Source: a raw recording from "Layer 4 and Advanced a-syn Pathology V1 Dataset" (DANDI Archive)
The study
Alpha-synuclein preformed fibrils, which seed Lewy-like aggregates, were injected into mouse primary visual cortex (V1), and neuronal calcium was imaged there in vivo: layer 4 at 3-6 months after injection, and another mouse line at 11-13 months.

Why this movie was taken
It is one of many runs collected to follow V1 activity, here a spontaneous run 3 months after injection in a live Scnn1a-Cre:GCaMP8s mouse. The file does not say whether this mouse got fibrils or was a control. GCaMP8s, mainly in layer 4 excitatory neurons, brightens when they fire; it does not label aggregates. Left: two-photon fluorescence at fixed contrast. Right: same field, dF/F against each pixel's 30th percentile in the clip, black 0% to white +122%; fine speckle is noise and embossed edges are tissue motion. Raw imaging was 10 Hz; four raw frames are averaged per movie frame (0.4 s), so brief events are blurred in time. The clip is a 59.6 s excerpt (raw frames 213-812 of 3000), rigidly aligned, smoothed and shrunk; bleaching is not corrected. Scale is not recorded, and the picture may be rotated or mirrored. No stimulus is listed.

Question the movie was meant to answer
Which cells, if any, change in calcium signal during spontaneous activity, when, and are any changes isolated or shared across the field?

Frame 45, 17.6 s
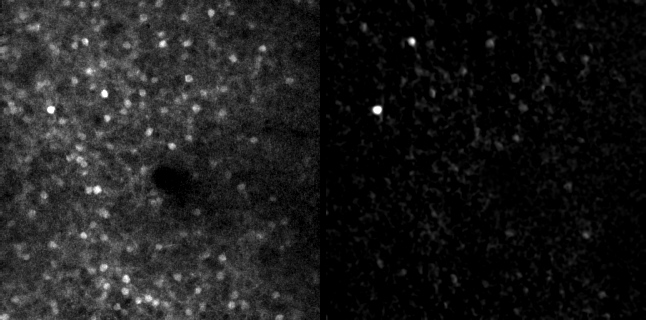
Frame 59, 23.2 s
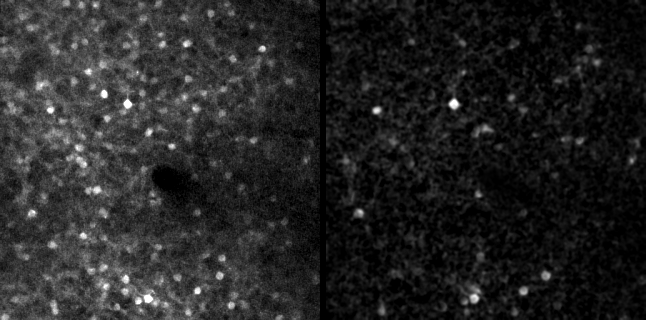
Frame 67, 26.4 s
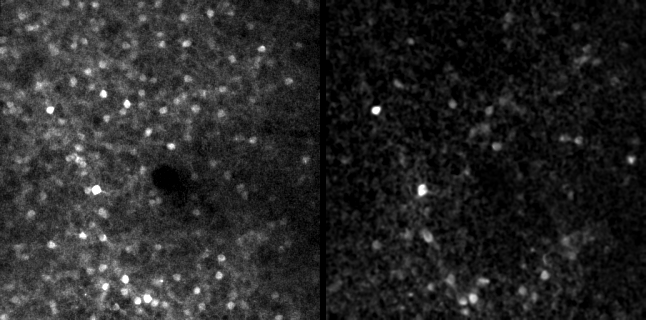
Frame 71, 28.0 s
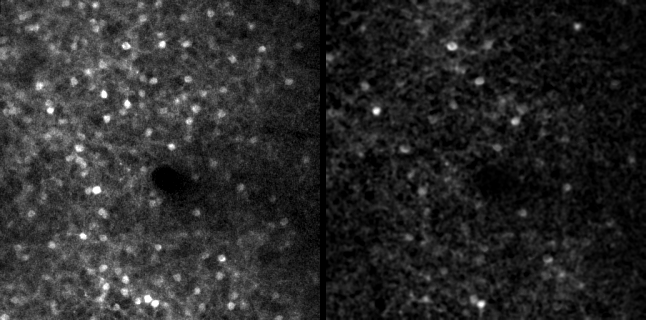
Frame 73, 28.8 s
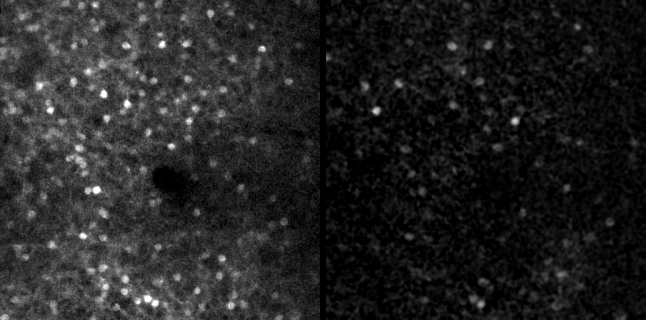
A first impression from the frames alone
One inconspicuous neuron stays raised for about 24 s in three surges. Seen: it is raised from about 15.6 to 40 s, with maxima near 17-22, 25-28 and 32-35 s and no return to baseline, although it is not unusually bright in raw fluorescence at rest. Established: GCaMP8s normally clears single-spike signals far faster. Inference: sustained spiking, hyperexcitability or impaired calcium clearance. The notes report another run of this mouse with a cell raised about as long, so it may be a recurring phenotype. Treatment is unknown.

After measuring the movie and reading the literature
One visual-cortex neuron stays active for 25 seconds
One neuron in a mouse's visual cortex stayed bright for about 25 seconds through four surges; similarly long spells appear in a few cells of other mice too, so it looks like a long bout of activity, and nothing here ties it to disease.

The plateau is real, and it is one cell. It stays above 25% dF/F from 15.2 to 40.8 s, for 23.6-26.4 s at thresholds from 20 to 60%, and for 26.4 s in the half of the soma away from its neighbour. In this clip 2 of 82 cells peaking above 50% last at least 20 s.

Two decisive tests cannot be run: electrical recording, and comparison of labelled fibril and control mice. What follows about cause is inference.

Could processing have made it? Averaging four frames blurs bursts together within 0.4 s, and smoothing adds to that, but neither can make 25 s. The fixed contrast clips the soma, so the flat top is partly display; the dimmer rim still shows four surges (17.6, 21.2, 26.0, 33.6 s) and never falls below 0.35 dF/F between them. The 60 s excerpt contains the whole event, but cuts long events in other movies and sets the baseline. Motion and neuropil do not explain it.

Sharp re-rises within the plateau show renewed calcium entry, and the cell returns fully to baseline. Slow clearance alone cannot do that. The rim does fall somewhat slowly: decays of 1.9, 2.9, 2.9, 2.7 and 4.3 s against a clip median of 1.97 s, the last at the 89th percentile of 139 events. This is inside the normal range but goes against my earlier statement of an exactly typical decay. Repeated firing is the simplest account; spikes are unseen, and plateau depolarisation is possible. Whether bursts are grouped beyond chance is undecided: random overlap gives P from 0.0003 to 0.09 depending on true burst height, before counting 82 cells.

Does it repeat? By a fixed threshold, runs of at least 20 s appear in 2 of 5 other movies, both of mouse 1389 (7 of 146 and 2 of 56 cells, the last two cut by the clip ends). Normalised to each cell's peak, they appear in 3 of 5, in mice 1389 (7 of 189), 1004 (3 of 133) and 1160 (3 of 83), and not in 9212 or 9047. The mouse-1389 phenotype suggested by the reader is therefore not supported. Treatment is unknown.

No source paper was found. The nearest paper opened reports single frontal neurons changing firing over tens of seconds in normal mice (PMC6458908); a fibril study found unchanged transient decay (PMC8643497). What remains new is only this example. Hyperexcitability is unsupported but not excluded.

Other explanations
- Impaired clearance in this cell (about 8%). For: rim decays in the slower half, the last at the 89th percentile. Against: the early burst is at the 46th percentile, all are within the population range, and clearance alone cannot make re-rises.
- Fibril-related hyperexcitability as cause (about 5-10%, overlaps with repeated firing). For: only mouse 1389 passes the fixed 25% rule for 20 s. Against: with amplitude normalised, mice 1004 (3 of 133) and 1160 (3 of 83) have such cells at rates like 1389 (9 of 324 spontaneous, 0 of 117 in the grating run); treatment is unknown.
- Chance overlap of independent bursts in an ordinary active cell: not excluded once clipping and the number of cells are counted. This is a version of the preferred explanation.
- Plateau depolarisation with few spikes: not testable here; known in culture.
- Indicator toxicity or nuclear filling (about 3%). Against: nuclear-to-ring ratio at the 45th percentile, full recovery. A first estimate put it at the 2nd percentile; that came from recentring.
- Motion, neuropil or neighbour bleed-through (under 2%): excluded by a check, 33 measurements.

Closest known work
Nearest: PMC6458908 (opened). Electrical recordings of single mouse frontal neurons show firing changes over tens of seconds to minutes, largely with arousal. Same: slow single-cell timescale in normal cortex. Differs: area and method. Left as new: only an example in V1 calcium imaging of this dataset.
- PMC8643497 (opened): calcium imaging nine months after striatal fibril seeding. Reports larger transients but unchanged decay, and cites slower decay in an overexpressing line. Differs: GCaMP6, isolated transients, striatal seeding; the passages read describe no 25 s bout.
- PMC9699699 (opened): ultralong calcium events with GCaMP6m overexpression in culture. Differs: viral, in vitro.
- PMC11452489 (opened): calcium signals from plateau depolarisations in culture, sub-second median.
- PMC10060165 (opened): GCaMP8s kinetics.

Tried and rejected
- Excess of long events in mouse 1389: depends on the fixed threshold; largely gone with amplitude normalised.
- Claim that bursts are grouped beyond chance: first test favoured it (P 0.003 or less); withdrawn after allowing for clipping and 82 cells.
- Claim that decay equals the clip median: came from clipped cores; the rim is somewhat slow.
- Decay resolution: simulated decays of 1.5-5 s are recovered (1.58, 2.04, 3.0, 5.0), but 0.3 s reads as 0.78 s, so fast clearance cannot be measured.
- Low nuclear ratio: recentring error.
- Matching the cell across runs: field correlation 0.072-0.078, no higher than between mice (0.055-0.077), so unmatched.
- Partner cells: best correlation 0.70 (x=86, y=41) against a typical best of 0.68.
- 9212 cell with a 37.6 s run: a dark paired cell in its difference image, drifting baseline and cut by the clip start; not used as a clean match.

